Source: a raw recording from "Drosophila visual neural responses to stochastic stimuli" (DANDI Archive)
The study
The authors change ion channel expression in single cell types of the fly motion-detection circuit and ask how the timing of excitatory and inhibitory inputs to the direction-selective T4 and T5 cells sets speed tuning. Two-photon imaging is done in the optic lobe of living Drosophila viewing visual stimuli.

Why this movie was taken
It is one recording of a collection comparing Tm3 neurons (excitatory medulla inputs to T4) under different slowpoke potassium channel manipulations. This female fly carries RNAi against slowpoke in Tm3; other files show overexpression. Tm3 expresses GCaMP6f (greyscale, brighter when calcium rises; 930 nm excitation). The file label says "Axons", but no structure is marked in the frames. One panel; scale not recorded. The clip is an excerpt, raw frames 725-1504 of 11577, four averaged per frame: 195 frames about 0.31 s apart, 0 to 59.69 s, assuming 13 Hz (a header says 3 Hz). Stored frames appear already motion-corrected, so black margins or jumps can occur; fixed contrast, 1 px smoothing, no bleaching correction. Stimulus content and times are not stored; stripes or uniform flicker are probably stray stimulus light. The clip was not chosen for its content and may be uneventful.

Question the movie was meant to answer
Does Tm3 calcium fluorescence change over time during the visual stimulus session, and if so where and with what time course?

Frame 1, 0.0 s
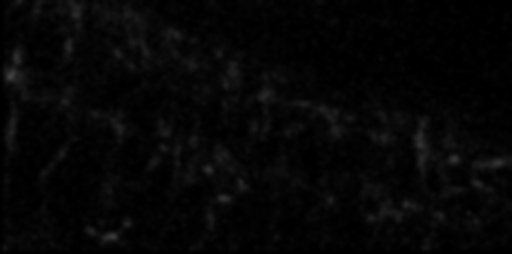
Tm3 neurons are transmedulla cells of the fly visual system that pool light-increment signals, largely from lamina L1, across several neighbouring columns in the outer medulla (PMC4496578). They carry these signals down an axon to layers M9 and M10, where their cholinergic arbors excite T4 dendrites (PMC5435463), and the axon then runs on to lobula layer Lo4 (PMC4496578). T4 compares this fast excitation with differently timed inhibitory and excitatory inputs, so the time course of the Tm3 response helps set the speed T4 prefers. Slowpoke encodes a BK-type potassium channel, opened by depolarization and calcium, that normally helps repolarize the membrane. RNAi against it in Tm3 could lengthen or reshape the response, and GCaMP6f reports the result as calcium, though filtered by the indicator's own kinetics.

At the start, Tm3 calcium looks low: the neurons show only faint, thin processes and scattered puncta, probably stretches of neurite and bouton-like swellings cut by a thin optical plane. Upright strands and a shorter bright segment near one edge stand out slightly, but one frame cannot separate higher calcium from more indicator or better focus. The patchy fragments form a sloping band bordered by nearly signal-free tissue; which medulla layer this is remains uncertain, although the file label suggests axons. Without a control or a time course, nothing here yet shows an effect of the knockdown.

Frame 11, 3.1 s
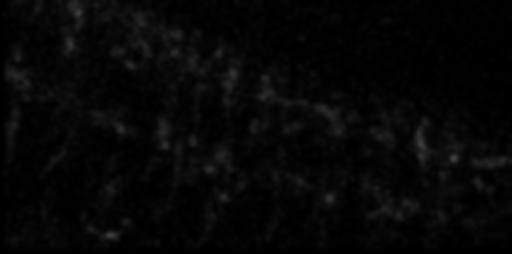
A small group of Tm3 processes fires a brief, local calcium transient. The branched neurite along the upper edge of the band is dim until about 1.5 s, brightens by 2.2 s, is strongest at its bend around 2.5 s, and has largely faded by 3.1 s. Its shape holds and most neighbours stay near their earlier level, so calcium entry explains this better than tissue movement.

Puncta and a thin process deeper in the band, roughly beneath it, brighten at the same time. They may be another arbor of the same Tm3 neuron, since Tm3 branches in several medulla layers, but no continuous axon links them here. Depolarization probably opened voltage-gated calcium channels, perhaps after a light increment in that column's small part of visual space; spontaneous activity is also possible.

The fall within roughly 0.6 s includes GCaMP6f's own decay, so it cannot reveal how slowpoke knockdown changes repolarization.

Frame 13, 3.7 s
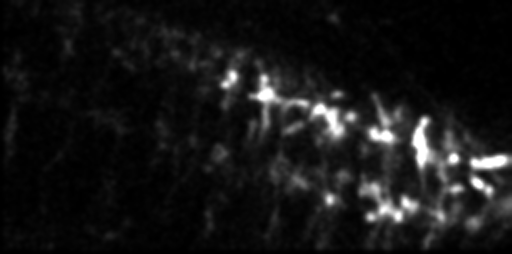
Tm3 neurons across many neighbouring columns now take up calcium together, a far larger response than the earlier local transient. The neurites in one half of the band begin to brighten by 3.4 s and are intense by 3.7 s, including the branch that fired before. The other half stays dim, and a few of its strands and puncta fade slightly. Existing arbors brighten without shifting, which argues against movement or stray light.

Because medulla columns map visual space, this sharp regional limit probably means a light increment reached only part of the field, depolarizing these cells through L1. A travelling edge is possible, but no clear sweep between columns is visible at this sampling.

Upper and deeper tiers rise together, and faint upright processes now appear between them, strengthening the idea that they are arbors of the same Tm3 cells in different layers. The brightest arbors saturate the display, hiding their true peak, and without a control the rise cannot be attributed to slowpoke loss.

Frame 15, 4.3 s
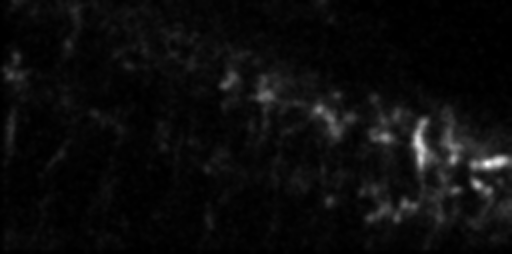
The Tm3 population is clearing its calcium almost as quickly as it took it up, but not at the same pace everywhere. In the middle columns, the deep punctum and clusters keep only about a fifth or less of their rise at 4.3 s, while the bend and upper arbors above them still hold about a quarter, after a larger gap at 4.0 s. Both tiers therefore fall within the same second, as expected if they belong to the same cells, with the deep arbors slightly ahead. Voltage-gated calcium entry has probably stopped as the cells repolarize, and pumps and buffers remove what entered. Either the light increment ended or Tm3 responded only transiently to a lasting one; without stimulus times these cannot be separated.

The upright neurite and the segments at the band's edge are not yet near rest: they keep about half of their rise at 4.3 s. Dimmer parts of those columns that never reached the display limit lag too, so a higher, clipped peak does not fully explain the delay. Excitatory drive may have lasted longer there, or clearance may be slower.

In the unresponsive half, puncta and strands at the far end dim slightly by 4.0 s, then brighten modestly at 4.3 s. This may be relief from inhibition or a light increment reaching those columns, but one frame is weak evidence.

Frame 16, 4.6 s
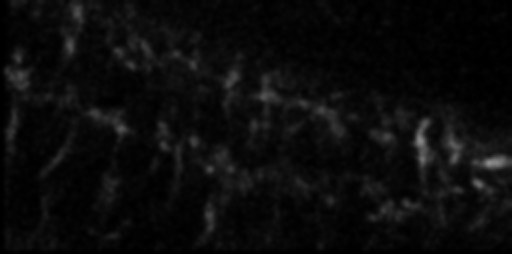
Calcium activity in the Tm3 population is now moving to the columns that stayed quiet during the large response. In that half, puncta in both tiers and the thin processes descending from the deeper tier brighten together at 4.6 s, while the previously active neurites keep fading, including the upright one and the segments at the band's edge. Opposite changes within one frame rule out a uniform flicker or gain change. A slight tilt of the tissue is harder to exclude, but the arbors keep their positions.

The modest brightening at the far end at 4.3 s was therefore probably the start of this rise. A light increment may now be reaching these columns, or they may be rebounding from inhibition, since some of them dimmed while their neighbours fired. The far end led the columns nearer the middle, which does not fit a simple sweep out of the first region. The bright segments' continued fall still includes indicator decay, so it says little about slowpoke.

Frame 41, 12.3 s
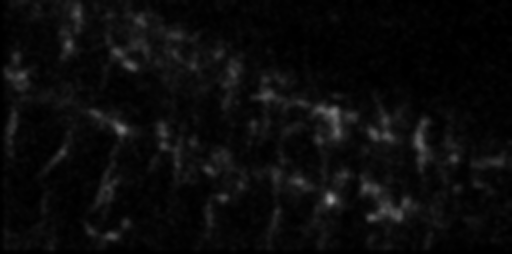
The far-half Tm3 cells finish the rise seen at 4.6 s, and activity then passes back through the middle columns toward the band edge. The far-end arbors and the axon-like processes below them are strongest at 4.9 s, the upper branch beyond the bend at 5.2 s, and the upright neurite and edge puncta make a small second rise at 5.8 s. This return order fits a light increment crossing neighbouring columns from the far end, although the later steps are weak. By 7.1 s both tiers are faint, probably because little excitatory drive reaches Tm3 or light decrements hold it hyperpolarized. The edge segment is back at its level of 0.0 s, still slightly brighter than most neighbours, so its earlier prominence may include more indicator.

Recovery is slow and uneven. Upper arbors inward of the upright neurite flicker up at 9.5 to 9.8 s, and the deep punctum beneath the bend strengthens from 11.1 s. By 12.3 s both tiers brighten more widely and that punctum dominates, with the bend rising above it, repeating the early pairing and supporting a shared cell or column. Edge segments stay modest, so different columns now lead.

Arbors keep their positions, and the deep curved process rises and falls with its neighbours more than it persists, so a focus change is not needed.

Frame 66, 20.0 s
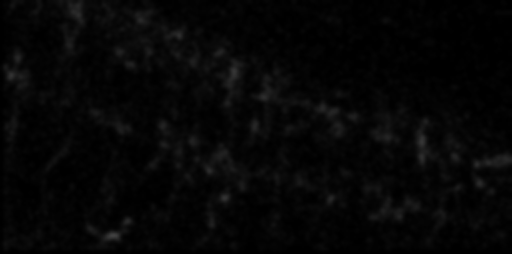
The Tm3 population completes a broad response, gives a strong one confined to the band-edge columns, then becomes quiet. The widespread rise seen at 12.3 s goes on building: the bend, the puncta and clusters beneath it and the curved process peak at 12.9 s, and the upper branch beyond the bend at 13.2 s. Most of this calcium clears by 13.5 to 13.8 s. The edge segments then start to rise at 14.5 s and peak at 14.8 s, with the upright neurite and nearby puncta strongest at 15.1 s. The bend, active in the large response at 3.7 s, does not join in, so this response covers fewer columns.

A light increment probably depolarized only the edge columns. Arbors in the far half fall slightly below their resting level from 14.2 s, just before the edge cells fire. That order suggests a light decrement there more than inhibition evoked by the edge response, although surround inhibition, known for medulla neurons (PMC13211874), could add to it. Opposite changes rule out uniform flicker.

By 16.0 s the edge response has largely gone, with a small excess left in the segments, perhaps residual calcium or indicator decay. Both tiers then stay low to 20.0 s, with slight recoveries. The deep curved process also nearly vanishes at 14.8 s, so its signal probably follows calcium.

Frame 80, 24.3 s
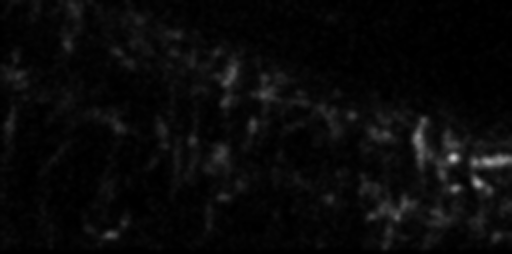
The Tm3 population gives a weak, staggered response, then a sharper one begins in the band-edge columns. Arbors at the far end and the bend with the deep punctum beneath it rise modestly together by 21.8 s, the deep clusters toward the edge follow by 22.2 to 22.8 s, and the upright neurite is strongest at 22.8 s. This order hints at activity shifting across neighbouring columns, as a moving light increment could produce, but the responses overlap and are small. By 23.7 s nearly all have dimmed.

The edge segments and nearby puncta stay low until 23.7 s, then brighten abruptly at 24.0 s, probably as a light increment depolarizes those columns, and hold about the same level at 24.3 s. The upright neurite joins more slowly, still rising at 24.3 s, as do some mid-band arbors more weakly, while the bend stays dim, much as at 14.8 s. Earlier notes grouped the upright neurite with the edge segments; its separate rise suggests different Tm3 cells with only partly shared input.

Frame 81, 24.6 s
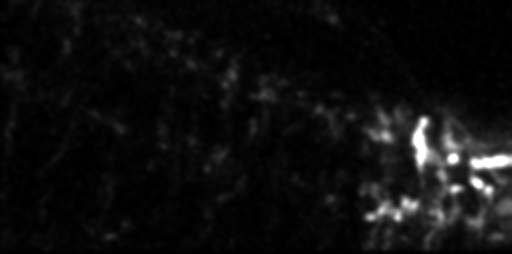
The Tm3 neurons in the band-edge columns now load strongly with calcium, so the rise that began at 24.0 s and paused at 24.3 s was the start of a large response. Within one 0.31 s step the edge segments, the round puncta and the upright neurite reach the display limit, and the deeper arbors beneath them brighten too. Both tiers rising together again fits single Tm3 cells depolarizing along their length. A faint process also appears beside the upright neurite, leading toward the puncta, probably a fine branch previously too dim to see.

The edge segments were ahead of the upright neurite at both 24.0 and 24.3 s, so the spread inward is more than an accident of one averaged frame. The boundary is sharp: far arbors and the deep curved process fade toward or below rest, as at 14.8 s. A local light increment with surround inhibition, or a decrement elsewhere, would explain this. Clipping hides the peak.

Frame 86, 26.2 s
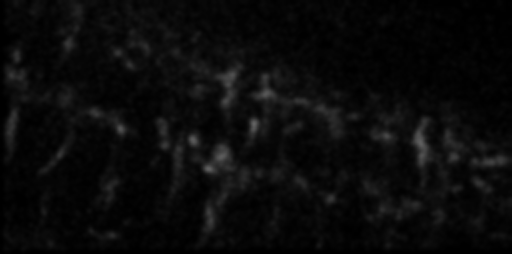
Calcium uptake in the Tm3 population spreads from the edge columns into their neighbours, then pauses before reaching the columns that had been quiet. The edge puncta are already past their peak at 24.9 s, while the upright neurite and the arbors just inward of it are at theirs. The upper branch near its bend is strongest at 25.2 s. This order supports the inward spread and fits a light increment moving across neighbouring columns, although activity seems to halt near the middle for most of a second.

The deep tier beneath the bend barely joins, so the pairing of tiers is not complete in this plane. The edge response then declines smoothly to near rest by 26.2 s, mixing cellular clearance with indicator decay.

Meanwhile the far-half arbors, below rest at 25.2 to 25.5 s, start to recover at 25.8 s. By 26.2 s both tiers brighten in place there and in the upper arbors next beyond the bend. As at 4.6 s, these columns rise after the edge response fades, through their own light increment, perhaps the same one moving on, or release from inhibition.

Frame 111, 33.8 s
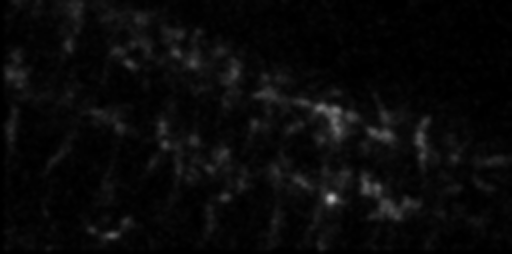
The far-half Tm3 cells fire their strongest response so far, the population falls quiet, and calcium then rises around the branch bend. The far half that was only recovering at 26.2 s loads in both tiers at 26.5 to 26.8 s, with the curved process and the axon-like strands below the deeper tier. Columns next to the bend peak slightly before the far arbors, so activity appears to travel on from the edge across the band, reaching the far columns about 2 s after the edge columns fired. A light increment moving across their receptive fields would explain this. By 27.4 s these cells have lost much of their calcium, and both tiers are faint at 28.6 to 30.2 s, probably as excitatory drive drops.

Recovery is slow and slight through 32.6 s. At 33.5 to 33.8 s the bend, its neighbouring upper segment and the deep punctum and arbors beneath load with calcium together, while the edge segments stay dim and the upright neurite rises only slightly. Probably a light increment reached these columns. The joint rise repeats the pairing at 2.5 s, so the weak deep response at 25.2 s suggests that some neighbouring Tm3 cells overlap here, rather than every arbor belonging to one cell.

Far arbors rise modestly, so surround inhibition is not evident this time.

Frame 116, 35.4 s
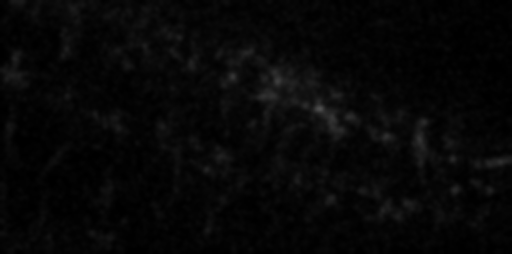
The Tm3 response around the bend winds down within about a second, while cells at both ends of the band peak slightly later. The bend and deep punctum hold their calcium until 34.2 s. The punctum then drops clearly by 34.5 s while the bend is still fairly bright, and both are faint by 35.1 s. This lag may reflect different calcium clearance in the two tiers or overlapping neighbouring cells, so it cannot be assigned to slowpoke loss.

The upright neurite, edge segment and arbors at the opposite far end are strongest around 34.5 s, then decline, probably because their columns receive light input later. Activity on both sides argues against a single edge sweeping one way.

At 35.4 s the upper arbors beside and at the bend brighten again, diffusely, while the deep tier stays dim. This may be the start of a new upper-tier response, but one frame cannot exclude a small focus shift.

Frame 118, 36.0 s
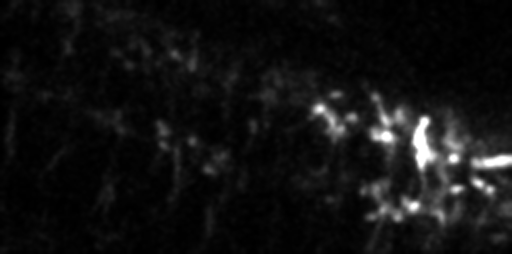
Tm3 neurons respond in sequence across neighbouring columns, this time from the bend out toward the band edge. At 35.7 s the bend and the arbors between it and the upright neurite are already loaded with calcium, and the upright neurite is rising, but the edge segments remain dim. By 36.0 s the edge segments, puncta and upright neurite reach the display limit while the bend has begun to fade. This order reverses the inward spread at 24.3 to 25.2 s, so a fixed difference in cell latency is unlikely; a light increment moving the opposite way probably explains it.

The deep tier follows, strengthening most at 36.0 s. A thin process now runs from the base of the upright neurite to deep swellings, the best evidence so far that one Tm3 cell links the tiers. The punctum beneath the bend stays faint, so it probably belongs to a different cell. Deep arbors in the far half rise slightly at 36.0 s.

The bend's brightening at 35.4 s now looks like response onset, although the diffuse arbors beside it did not follow.

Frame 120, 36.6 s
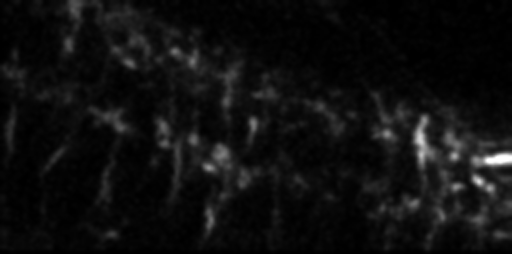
The Tm3 population now responds in both halves at once, while the bend that started the response shuts off first. The bend has lost most of its calcium by 36.3 s, just as the edge segment reaches its highest level, and the upright neurite drops largely below the display limit by 36.6 s, when part of the edge segment is still clipped. This matching order of onset and decline supports the outward sequence, probably a light increment crossing neighbouring columns, although clipping prevents a fair comparison of decay rates. The deep arbors beneath the upright neurite fade from 36.3 s, so neither tier holds calcium much longer there.

The far-half cells, rising slightly at 36.0 s, brighten strongly at 36.3 s in both tiers and in the thin processes below the deeper one, probably axon segments. Columns nearer the middle peak then, and those at the very far end are later, rising by 36.6 s, so activity seems to leave the bend region in both directions. Unlike at 4.6 and 26.2 s, the far cells do not wait for the edge response to fade. Release from inhibition by the edge half is therefore unlikely here; a separate or expanding light increment fits better.

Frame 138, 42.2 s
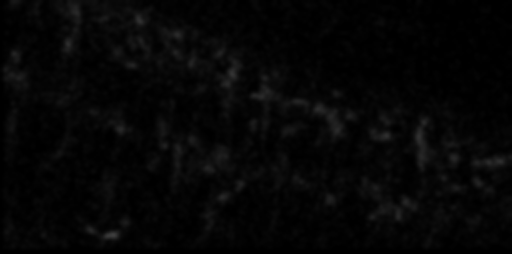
The Tm3 population shuts down across most of the band, apart from a small response at its far end, and then stays near rest. The far-half rise was short: by 37.5 s those arbors and the axon-like processes below them are faint, and so are the edge segments and upright neurite. The edge segment keeps a small excess at 37.5 s that is mostly gone by 38.2 s, a tail that mixes calcium clearance with indicator decay. Arbors at the extreme far end, which had joined the last response least, roughly double at 38.2 s and fade within about a second, probably because a light increment reached only those columns.

From about 39 to 42.2 s both halves stay low together, unlike the earlier alternation. Excitatory drive from L1 has probably dropped everywhere, through a stimulus pause, a steady screen or sustained darkness. A faint rise among edge puncta at 41.2 s is too small to call a response.

The deep curved process stays relatively visible, probably from more indicator or higher resting calcium. Slowpoke-knockdown Tm3 cells can therefore return to a low calcium level after strong responses, though without a control subtler slowing remains possible.

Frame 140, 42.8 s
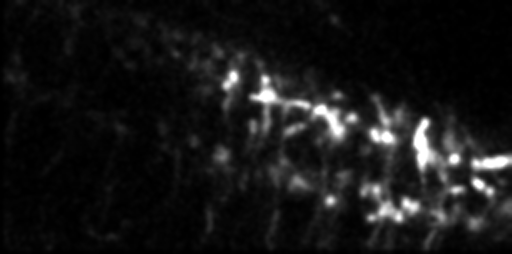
Tm3 neurons across the edge half leave rest together and load heavily with calcium within two frames, their broadest response since 3.7 s. At 42.5 s the edge segments, upright neurite, bend and deep arbors are already rising, and by 42.8 s many reach the display limit. No column clearly leads, unlike at 24.3 or 35.7 s, so a light increment probably covered these columns almost at once, although a fast sweep could be hidden at this sampling.

Both tiers rise in step, including the punctum beneath the bend that stayed faint at 36.0 s. A faint process now joins the paired upper puncta to the deep cluster, and thin probable axon segments brighten below it, further support for single cells spanning the tiers.

The deep curved process dims from 42.5 s, but the far-half arbors stay at their resting level while their neighbours fire. Suppression is therefore local rather than general in the far half, from inhibition or a decrement over the curved process's part of visual space. The preceding quiet reflected missing drive, not unresponsive cells.

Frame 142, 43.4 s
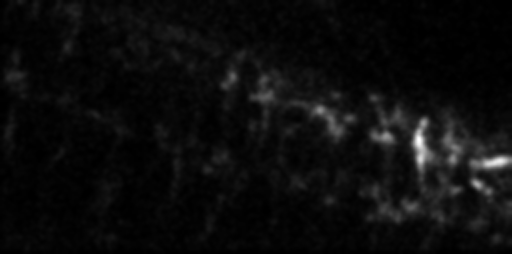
The Tm3 population ends most of its broad response within about 0.6 s, and in the middle columns the deeper arbors run ahead of the upper ones. By 43.1 s the deep punctum, clusters and probable axon segments hold slightly under half of their rise, against about 60 percent in the bend and other upper arbors. The lag first noted at 34.5 s therefore recurs across several columns, and it is present in parts that never clipped. The deep arbors had also risen further by 42.5 s, and from 43.1 to 43.4 s the tiers fall at nearly similar rates. Earlier calcium entry and shutoff in the deep tier may therefore matter more than faster clearance, though a finer time scale would be needed to tell them apart.

The upright neurite and edge segment still reach the display limit at 43.1 s and keep about half of their rise at 43.4 s. All these columns rose nearly together, so this order is probably not a sweep; unclipped parts of the edge columns also fall late, which favours longer drive over larger peaks alone.

At the opposite far end, puncta and thin processes brighten slightly at 43.4 s, perhaps the start of another handover between halves, though one frame is weak evidence.

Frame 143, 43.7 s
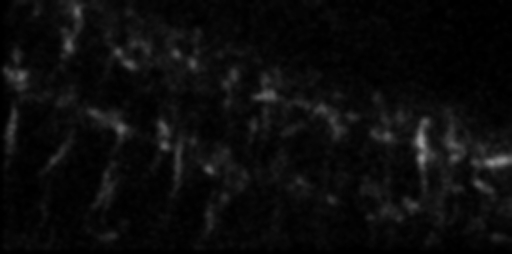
Tm3 activity passes to the far half, so the slight brightening there at 43.4 s was the start of a real response. Within one frame, the upper puncta, the deeper arbors and the thin processes descending below them load with calcium together, with no column clearly leading except a small head start at the far end. These spaced, roughly parallel processes are probably axon segments, seen best when their cells are active; Tm3 axons do run on from the medulla to the lobula (PMC4496578).

Meanwhile the upright neurite, edge segment and nearby puncta keep losing calcium, while the upper arbor beside the bend hardly changes, so a uniform light or gain change cannot explain the switch.

The far cells rise as the edge half clears, as at 4.6 and 26.2 s, but most of them were at rest rather than suppressed while it fired, and at 36.3 s they rose with the edge cells at their peak. The delay from edge onset therefore ranges from almost none to roughly 2 s. Rebound from inhibition fits this poorly; separate or moving light increments fit better.

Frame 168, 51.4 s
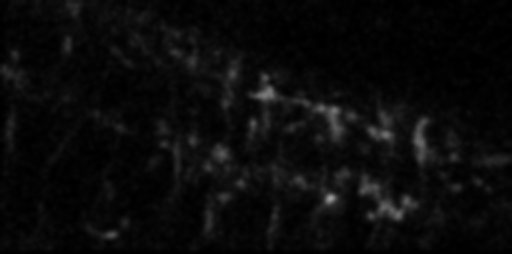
The Tm3 population ends the far-half response with activity passing toward the middle, rests for several seconds, then responds again in its middle columns. After the far end peaks at 43.7 s, the far arbors nearer the middle and the upper branch beyond the bend are strongest at 44.0 to 44.3 s, while the bend itself stays dim. This repeats on a small scale the return order seen after 4.9 s and fits a light increment moving across columns. The far arbors and their probable axon segments have lost most of their calcium by 44.9 s, so this rise was short too. Both tiers are faint by 46.2 s and stay low through 50.2 s, with only slight, unsustained flickers, probably because light-increment drive is weak.

From 50.8 s calcium ramps up, and by 51.4 s the bend, the paired upper puncta, the deep punctum and the deep clusters are loaded together, with a smaller rise in the upright neurite. Edge segments stay dim, so a light increment probably reached only the middle columns. The deep clusters are strong while the upright neurite is modest, which favours the paired puncta as their main upper partner and weakens the earlier link to the upright neurite.

Far arbors and the deep curved process do not dim, as at 33.8 s, so opposing suppression does not accompany every response.

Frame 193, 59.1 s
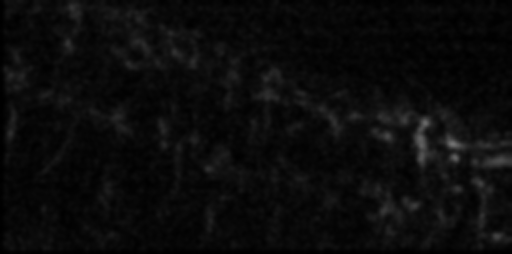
The Tm3 population completes its middle response, alternates between edge and far half, then changes state abruptly. The middle columns keep loading past 51.4 s, the deep punctum peaking near 51.7 s and the bend and the branch beyond it at 52.3 s, then drop by half at 52.6 s. Far arbors fall below rest from 53.2 s, and the edge columns fire at 53.5 to 54.2 s without the bend, so the dimming precedes the edge response, as at 14.2 s. A dark-to-light boundary could explain both; inhibition evoked by the edge cells alone fits less well.

At 54.8 s the far half brightens severalfold in one frame, in both tiers and the probable axon segments, peaks by 55.1 s and is low again by 56.6 s. In the same frame tissue-free background steps up and gains stripes, probably stray light from a brighter screen, so a change of stimulus probably drove this response.

Also at 54.8 s a second thin process beside the edge segment and a descending one below it become clear, and they persist to 59.1 s, while the edge columns stay at about twice their resting level. Fainter versions were visible as earlier edge responses faded, so sustained light drive to particular Tm3 cells is plausible. A small axial focus shift is not excluded, so this persistence cannot be read as slowed repolarization.

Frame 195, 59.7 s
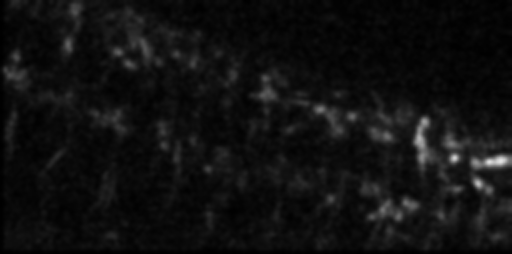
The Tm3 population begins another response as the clip ends, this time across both halves at once. Calcium signal is steady at 59.4 s. At 59.7 s the edge segment roughly triples, the round puncta, upright neurite and deep clusters brighten strongly, and the bend, the punctum beneath it and the far arbors of both tiers nearly double. The extra thin process beside the edge segment and the descending one below it remain, so the plane need not have moved back; they only look fainter beside brighter neighbours. Stray background light does not change, so uniform light leak cannot produce the rise. A widespread light increment would explain it, but one frame cannot show its course.

Across the clip, Tm3 calcium clearly changes over time, in column groups. Strong responses usually rise within one to three frames and clear within about a second, while weaker ones can build over 1.5 to 2 s. Any slowpoke effect would need stimulus times and control cells.

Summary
Tm3 neurons pool light-increment signals, largely from lamina L1, across neighbouring columns (PMC4496578) and carry them to M9 and M10, where cholinergic arbors excite T4. GCaMP6f reports their calcium, slowed by the indicator.

Tm3 cells alternated between low calcium and brief responses in groups of columns. A local transient around the branch bend (2.5 s) was followed by a broad edge-half response (3.7 s), then the far half (4.9 s) and a weak return toward the edge (5.8 s). A broad, moderate response peaked at 12.9–13.2 s, and edge columns responded alone at 14.8 s. Activity spread inward from 24.0 s to the bend at 25.2 s and reached the far half, strongly, at 26.8 s. It spread outward at 35.7–36.3 s, with the far half rising at the same time. After rest, the edge half fired almost together (42.8 s), then the far half (43.7 s). Middle columns led at 33.5 and 52 s, and edge columns at 53.8 s.

Upper and deeper arbors usually rose together, consistent with single cells spanning layers. Local or moving light increments probably drove these patterns. At 54.8 s stray light stepped up as the far half fired, so the stimulus probably changed; extra processes appeared and stayed, through sustained drive or a small focal shift.

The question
Partly answered. Tm3 calcium fluorescence clearly changes over time, in both tiers and in column groups that differ between events. It is low at 0.0 s, rises broadly but moderately at 12.3–13.2 s, centres on the bend and the punctum beneath at 33.8 s, and is intense across the edge half at 42.8 s while the far half stays near rest. Strong responses rise within one to three frames (0.3–0.9 s) and clear within about a second; weaker ones build over 1.5–2 s, and rests last several seconds. Clipping hides peaks. Except for the probable screen change at 54.8 s, no response can be tied to a stimulus. The other flies' clips come from other stretches of the session, so they do not serve as matched controls for a slowpoke effect.

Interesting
First, the far half often rises as the edge half clears (4.6, 26.2, 43.7 s), but at 36.3 s it rose with the edge at its peak, and in edge-only events it dimmed before the edge fired (14.2, 53.2 s). This favours light and dark reaching different columns over rebound from inhibition. Confidence is fairly high for the timing, low to moderate for the cause. Map receptive fields with the known stimulus, then silence candidate inhibitory inputs.

Second, in the middle columns deep arbors ran ahead of upper ones in some events (3.7–4.3, 34.5, 42.5–43.4 s), even where nothing clipped, but not clearly at 52.6 s. Compartments may differ in the timing of calcium entry or clearance, which would matter if the deep arbors drive T4, but their layer is unidentified. Confidence is moderate for the lag, low for the mechanism. Image single labelled Tm3 cells faster, with control and knockdown, alongside a voltage indicator.

Third, activation order reverses between events (from the edge inward and on to the far half at 24.0–26.8 s, from the bend outward at 35.7–36.3 s). This argues against fixed latency differences and suggests moving light increments. Confidence is moderate for the order, low for the cause. Align faster recordings to stimulus frames.

